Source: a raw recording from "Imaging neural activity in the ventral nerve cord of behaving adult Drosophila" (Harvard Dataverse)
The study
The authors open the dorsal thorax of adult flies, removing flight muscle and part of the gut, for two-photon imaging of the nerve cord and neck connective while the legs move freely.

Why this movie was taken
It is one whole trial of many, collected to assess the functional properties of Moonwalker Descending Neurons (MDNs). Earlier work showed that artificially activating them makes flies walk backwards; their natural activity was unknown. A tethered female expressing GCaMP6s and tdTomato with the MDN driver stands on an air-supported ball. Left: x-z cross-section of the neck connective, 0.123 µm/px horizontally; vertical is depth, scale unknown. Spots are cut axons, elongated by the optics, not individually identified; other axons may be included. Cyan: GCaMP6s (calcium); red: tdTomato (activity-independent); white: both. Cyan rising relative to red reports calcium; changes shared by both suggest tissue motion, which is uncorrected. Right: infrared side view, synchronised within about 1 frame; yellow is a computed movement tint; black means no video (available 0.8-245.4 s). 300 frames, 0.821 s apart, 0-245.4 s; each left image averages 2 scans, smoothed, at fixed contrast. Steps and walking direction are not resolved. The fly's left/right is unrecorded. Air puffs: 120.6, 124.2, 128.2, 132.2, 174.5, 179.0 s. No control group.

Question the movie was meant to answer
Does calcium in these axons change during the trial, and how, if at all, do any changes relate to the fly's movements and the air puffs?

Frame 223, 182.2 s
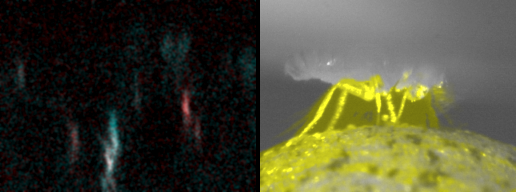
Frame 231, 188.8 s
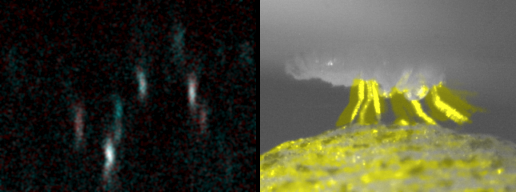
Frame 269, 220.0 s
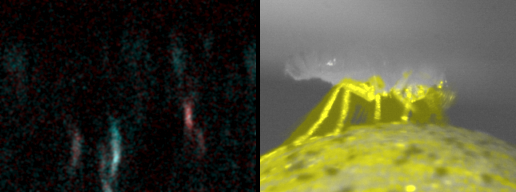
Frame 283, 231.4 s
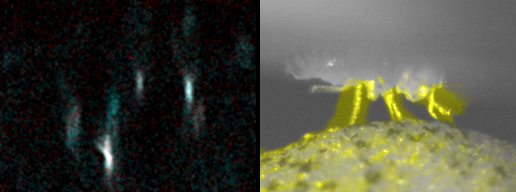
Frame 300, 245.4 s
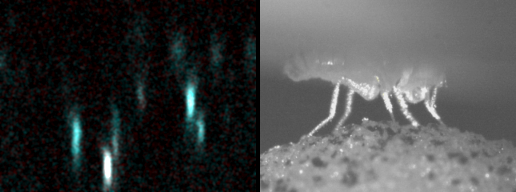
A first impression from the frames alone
The labelled axons reach their strongest, sustained shared calcium rise while the fly stands still. Seen: at 239.7 s all three side profiles shift toward GCaMP6s in the sample in which legs and ball stop. They stay strongly GCaMP6s-rich to 245.4 s, while the deeper middle strand stays white and the small middle profile greyish. Profile spacing is kept. Established: artificial MDN activation drives backward walking, so quiet stance is not the obvious context for peak activity. Inference: firing is maintained, because earlier bouts faded within a few seconds. It could be a halt or hold command, preparation for reversal gated by posture, or a brain state. It fits the 199.4 s event, but stops at 67-69 s and 176.5 s raised nothing, and the trial ends before the bout does.

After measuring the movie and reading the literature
Backward-walking neurons can stay active while standing
In 4 of 9 pauses by one fly, nerve fibres labelled as backward-walking commands carried a high calcium signal, once for 28 seconds with almost no leg or ball movement, but the other 5 pauses lacked it and a second fly did not clearly repeat it.

What could not be tested comes first: walking direction and speed at full rate, axon identity, leg posture, and any manipulation. The mechanism is therefore open, and the sustained form of this finding rests on one animal.

Moonwalker descending neurons (MDNs) command backward walking when artificially activated. The first reader saw the labelled side axons light up at the end of this trial as the fly stood. That is real. After registration the left axon's calcium/reference ratio climbs from 1.3 to about 3 at the stop, and remains there for the last 5 s, with both right axons following. Reference strands in the same frames stay flat, and the result survives removal of saturated pixels and changes of background. But it is not the trial's maximum: frame 287, during movement, is higher. The episode began about 10 s earlier, dipped, and rose again at the stop.

A second trial of the same fly gives the strongest case: a five-fold rise held for 28 s with legs and ball nearly motionless. The same axons elsewhere lose half their signal in 2.5-4.1 s, so firing was probably maintained.

Standing is not sufficient. In fly 1, 4 of 9 stops are high and only 2 are sustained near maximum; 5 are ordinary or low. In fly 3, 1 of 9 and 7 of 21 stops reach the upper quarter of the ratio, no more than weakly above chance, and in the first of those trials the ratio fell in all 9 stops. So this is an occasional state, clear in 1 of 2 flies.

My preferred reading, at about 35%, is a reversal drive that overlaps arrest of forward walking. The ball entered rightward, which I take to be the backward-walking direction, in 3 of 3 trackable high stops against 1 of 5 low stops. Against it: small numbers, one clear counterexample, and half-rise ahead of the stop in only 2 of 4. Posture is a serious rival, since ratio follows connective depth across stops in fly 1, though not in fly 3. A slow brain state is another.

The source paper links MDN events to brief backward walking. It uses steep onsets, a 2.5 s minimum baseline and excludes the first and last 10 s, so plateaus would tend to be passed over. Related papers show that MDN circuits can halt larvae, that Pair1 makes adults immobile, and that a brake neuron can override MDN. I found no report of natural MDN activity held through quiet stance, in a limited search. Stop-aligned ratios with full-rate ball velocity and leg posture, across all MDN trials and the three flies, would decide it.

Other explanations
1. Posture or leg load, such as a braced stance (25%). For: across stops in fly 1 G/R follows connective depth (r=0.87, n=4; r=0.95, n=5). Against: tiny n, absent in fly 3 (r=0.49, n=9; -0.06, n=21); f13-14 of trial 1320 stay high at depth shifts of -6 and -9 px. Leg posture was not measured.
2. Slow brain state (25%). For: stops are heterogeneous, and fly 3 shows slow waves largely independent of stopping. Against: in fly 1 the main rises fall within about 5 s of a stop.
3. Ordinary backward-walking activity with slow ball rotation (about 10%). For: rightward creep in f293-300, and +18 px over f168-180. Against: no stepping; creep fades to 0.1-0.2 px per frame while G/R stays maximal; the 28 s stop moves 0.3 px or less in most frames, with exceptions of +2.8, -0.6 and -3.8 px.
4. Motion, focus, gain or display artefact (under 3%). Against: reference spots flat, result stable to background and saturation choices. Reported against me: tdTomato also rises 12-17% (left and larger right axon) in the main bout and 16-35% in the 28 s stop, from less motion blur or green bleed-through; green rises over four-fold in the main bout and about five-fold or more in the 28 s stop.
5. Off-target axons in the driver: not testable here.

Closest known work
Nearest: PMC6197219 (opened), the same data and axons. Same: bilateral MDN events with movement. Different, and what is left as new: MDN calcium held for 5-28 s without stepping, in 4 of 9 stops high and 2 of 9 sustained near maximum.
PMC7710706 (opened passages): MDN leg circuits; argues for tonic MDN activation and cites 'a sustained calcium response in the MDNs during bouts of backward walking'. Sustained, but in backward walking.
PMC8298091 (opened passages): activating Pair1, the persisting MDN partner, makes adults immobile. Artificial; no natural MDN recording.
PMC6097840 (opened passages): larval MDNs activate backward and halt forward crawling.
PMC13001486 (opened passages): with optogenetic MDN activation, Inx8-knockdown flies paused while controls went backward.
PMC11446846 (opened passages): co-activating BRK holds flies still despite MDN drive, also when decapitated.
PMC9605690 (opened passages): a very small fraction of descending neurons encode resting; no link to MDN in the passages read.

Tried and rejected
'Strongest of the trial': rejected (f287 while moving). General rule that stillness raises calcium: rejected (5 of 9 stops in fly 1 not high; fly 3). The circular-shift test gives +0.84 and +1.42 log2 in the fly 1 trials (none of 5,000 shifts as extreme, but resting on two high stops per trial), and -0.30 (p=0.11) and -0.08 (p=0.54) in fly 3. Ball direction as sole discriminator: rejected (f247-251). My earlier statement that all high bouts begin before the stop: corrected to 2 of 4 by half-rise. Whole-run ball shifts: replaced by frame-by-frame matching. Walking direction during movement: not measurable, match scores mostly 0.1-0.3. 
Could processing produce it? Averaging of 2 scans and smoothing (about 0.8 s) cannot make a 5-28 s plateau or change one set of axons only; smear during movement could lower both channels, and red is 12-35% higher when still, but the ratio is largely protected and low stops are equally still. Fixed display contrast saturates 8-13% of right-axon pixels in most plateau frames, flattening it; unsaturated pixels give the same result. A single x-z section does not identify the axons. The bout is truncated by the end of the recording.

